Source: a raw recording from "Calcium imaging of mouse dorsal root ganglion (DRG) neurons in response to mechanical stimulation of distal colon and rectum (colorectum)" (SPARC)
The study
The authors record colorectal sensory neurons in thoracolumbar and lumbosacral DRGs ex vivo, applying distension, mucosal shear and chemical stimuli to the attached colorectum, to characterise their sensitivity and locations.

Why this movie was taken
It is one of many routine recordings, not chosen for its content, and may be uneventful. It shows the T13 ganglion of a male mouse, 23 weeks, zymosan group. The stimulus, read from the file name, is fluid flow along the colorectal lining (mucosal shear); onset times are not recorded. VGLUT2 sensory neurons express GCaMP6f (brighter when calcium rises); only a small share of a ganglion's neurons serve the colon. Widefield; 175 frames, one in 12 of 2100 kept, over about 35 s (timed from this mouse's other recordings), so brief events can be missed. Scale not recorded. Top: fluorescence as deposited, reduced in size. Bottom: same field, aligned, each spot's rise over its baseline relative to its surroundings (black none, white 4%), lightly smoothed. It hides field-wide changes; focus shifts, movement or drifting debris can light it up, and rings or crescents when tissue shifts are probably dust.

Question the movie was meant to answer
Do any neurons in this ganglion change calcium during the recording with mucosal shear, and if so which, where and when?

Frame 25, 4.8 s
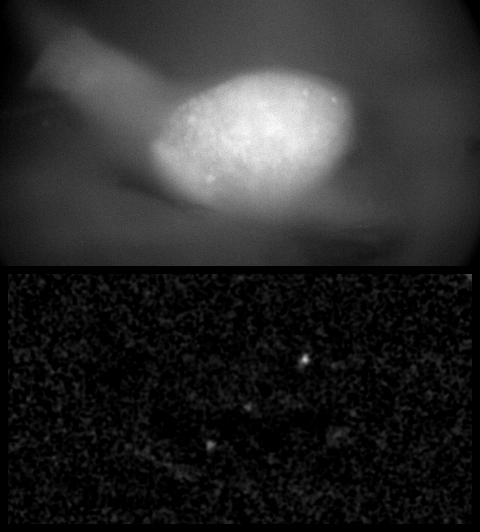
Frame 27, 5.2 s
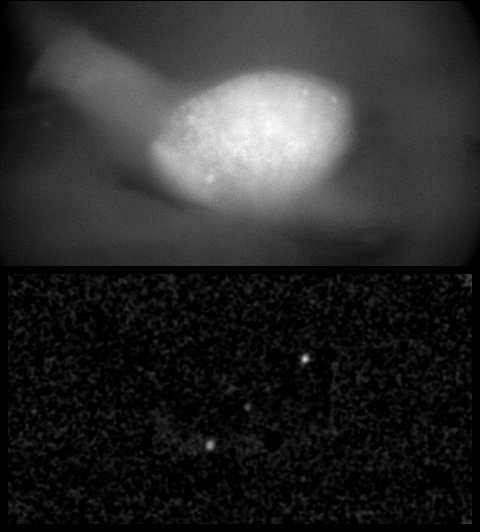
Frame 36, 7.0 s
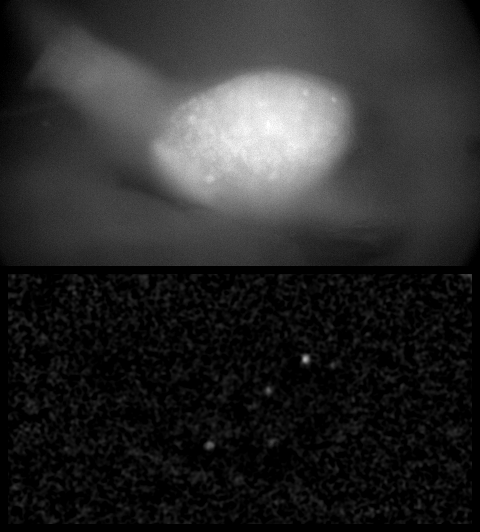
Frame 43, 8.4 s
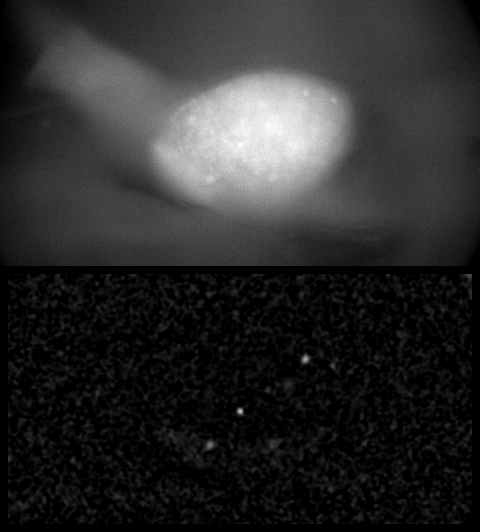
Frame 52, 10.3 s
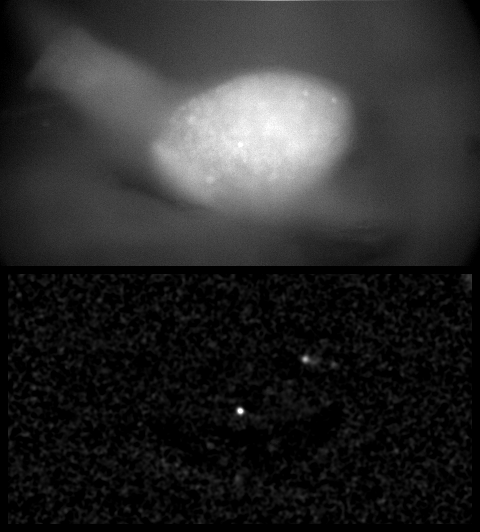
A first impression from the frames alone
Three somata load calcium one after another once the ganglion starts to jerk, and each follows a different time course. Seen: after jerking begins at about 4.6 s, the fourth neuron rises at about 5.0-5.2 s, the side-margin cell farther from the trunk at about 5.8 s and the strong mid-ganglion neuron at about 8.0 s. The first then fluctuates, the second holds, and the third plateaus and later bursts. Established: spikes invading the soma raise GCaMP6f, and afferents differ in threshold and adaptation. Inference: shear is the likely common trigger. The staggered delays could reflect a flow front reaching receptive endings at different places along the gut, or different thresholds. Coincidence with spontaneous firing cannot be excluded in one run without a flow marker.

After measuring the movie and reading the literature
Three gut-ganglion neurons switch on one after another
Three nerve cells in one recording of a mouse ganglion really do brighten one after another around the start of tissue jerking, but the sequence was seen once, did not appear in three other recordings of the ganglion, and cannot be told apart from cells that are active anyway.

The tests that would settle the cause, a repeat shear run in the same focal plane, a no-flow run and the valve times, were not available. The interpretation is therefore open.

The observation stands. Three of three named cells rise in order at about 4.8, 5.7 and 7.9 s, with non-overlapping confidence ranges and the same order for three ROI sizes. Their ranges, 3.9-7.2%, exceed the maximum of 200 control spots, 1.45%, and simulated motion gives under 0.1% after registration. Timing comes from the fluorescence panel, not the lit-up display, which lags and clips. Widefield haze dilutes amplitudes and could mix cells at different depths; keeping one frame in 12 hides single spikes and limits timing to about 0.2 s; neither could create the 1-3 s stagger. That the rises are firing is inference from known GCaMP6f behaviour.

The fourth neuron begins at about 4.0 s, before the strong jerking at 4.6 s. I first took this as evidence against shear. A further check showed a small image shift at 3.6 s in both shear runs, which may be the valve opening, so this point no longer counts against shear and I raised that rival to 0.35.

What still counts against a shared shear trigger: the sequence appears in 0 of 3 other movies of the ganglion. Only one of those is a shear run, in another plane, where the far-margin and mid cells may be out of focus. The fourth neuron's position also lights up in 1 of 2 probable distension runs, from 3.4 s, with motion only from 5.8 s; that could be ongoing activity, an early distension response, or a different cell at another depth. In the main movie 4 of 11 spots start brighter than they end or dip, and 1 of 11 climbs mainly after jerking has stopped. Across four movies 8 of 50 onsets fall in the first 4 s of jerking, no clear excess (p = 0.27; shear runs 6 of 33, p = 0.21). These few events cannot exclude a response either. For shear: no threshold onset precedes the jerk in the main movie, three follow it from flat baselines, and two of the three fade at or after its end.

I judge a mixture of ongoing activity and perhaps one or two ordinary responders most likely (0.55). A flow front has no direct support.

PMC7991386 reports single-cell shear responses from this preparation and may plot similar traces in Figure 6; the parts read do not give onset order. Spontaneous DRG transients in inflammation are known (PMC11017743). What is left as new is one unreplicated order of three cells.

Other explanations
1) All three shear-evoked, differing in threshold, conduction or adaptation (about 0.35, raised after). For: both shear runs move at 3.6 s, so flow may start then and even the first cell's 4.0 s rise would follow it; flat baselines; two cells fade after 27 s. Against: no repeat; far-margin cell outlasts the jerking by seconds; largest rise per kept interval (0.2 s) at radius 3 is 1.1-2.0%, under the papers' 3% in 200 ms criterion, though one-in-12 sampling, ring subtraction and widefield haze make this comparison loose.
2) Flow front reaching endings in order (about 0.03): receptive fields unknown, no reversal or repeat; 20-30 mL/min should fill a mouse colorectum faster than a 3 s spread (inference).
3) Motion, focus or dust (about 0.03): see surrogate and controls. In the T12 movie dust crescents rise together with motion and fall with it, unlike these staggered spots.
4) Delayed gut contraction or other secondary stimulus (about 0.04): untestable.
Limit on my own evidence: in the distension runs, rises before motion (fourth neuron 3.4 s; others 2.6 and 4.0 s) could be answers to an early low-pressure step that moves nothing, so they are not proof of spontaneous firing.

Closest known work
PMC7991386 (opened, parts): nearest; same preparation, indicator, stimulus and motion correction; reports classes, not order. PMC6513768 (opened, parts): 791 lumbosacral afferents, typical single-cell shear trace in Figure 3C; not T13, no order in the parts read. PMC11017743 (opened, passages): spontaneous DRG calcium transients in inflammatory pain, blocked by lidocaine; in vivo L4, paw. PMC3791392 (abstract only): stretch-activated firing of colonic endings. Left as new: only the onset order of three cells in one run.

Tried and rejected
Motion or dust as cause of the three rises. Treating Lyr1 and Lyr2 shear files as simultaneous planes: displacements uncorrelated at every lag (at most 0.16), so probably separate runs, camera timing undocumented. T12 rises as a positive control: include dust crescents. Bottom panel for timing: it lags about 1 s for the far-margin cell. My first-draft argument that the fourth neuron fires before the stimulus: withdrawn, because both shear runs show a shift at 3.6 s. My first-draft claim that random timing explains the cluster: lowered, as the rate test is non-significant rather than evidence for randomness.

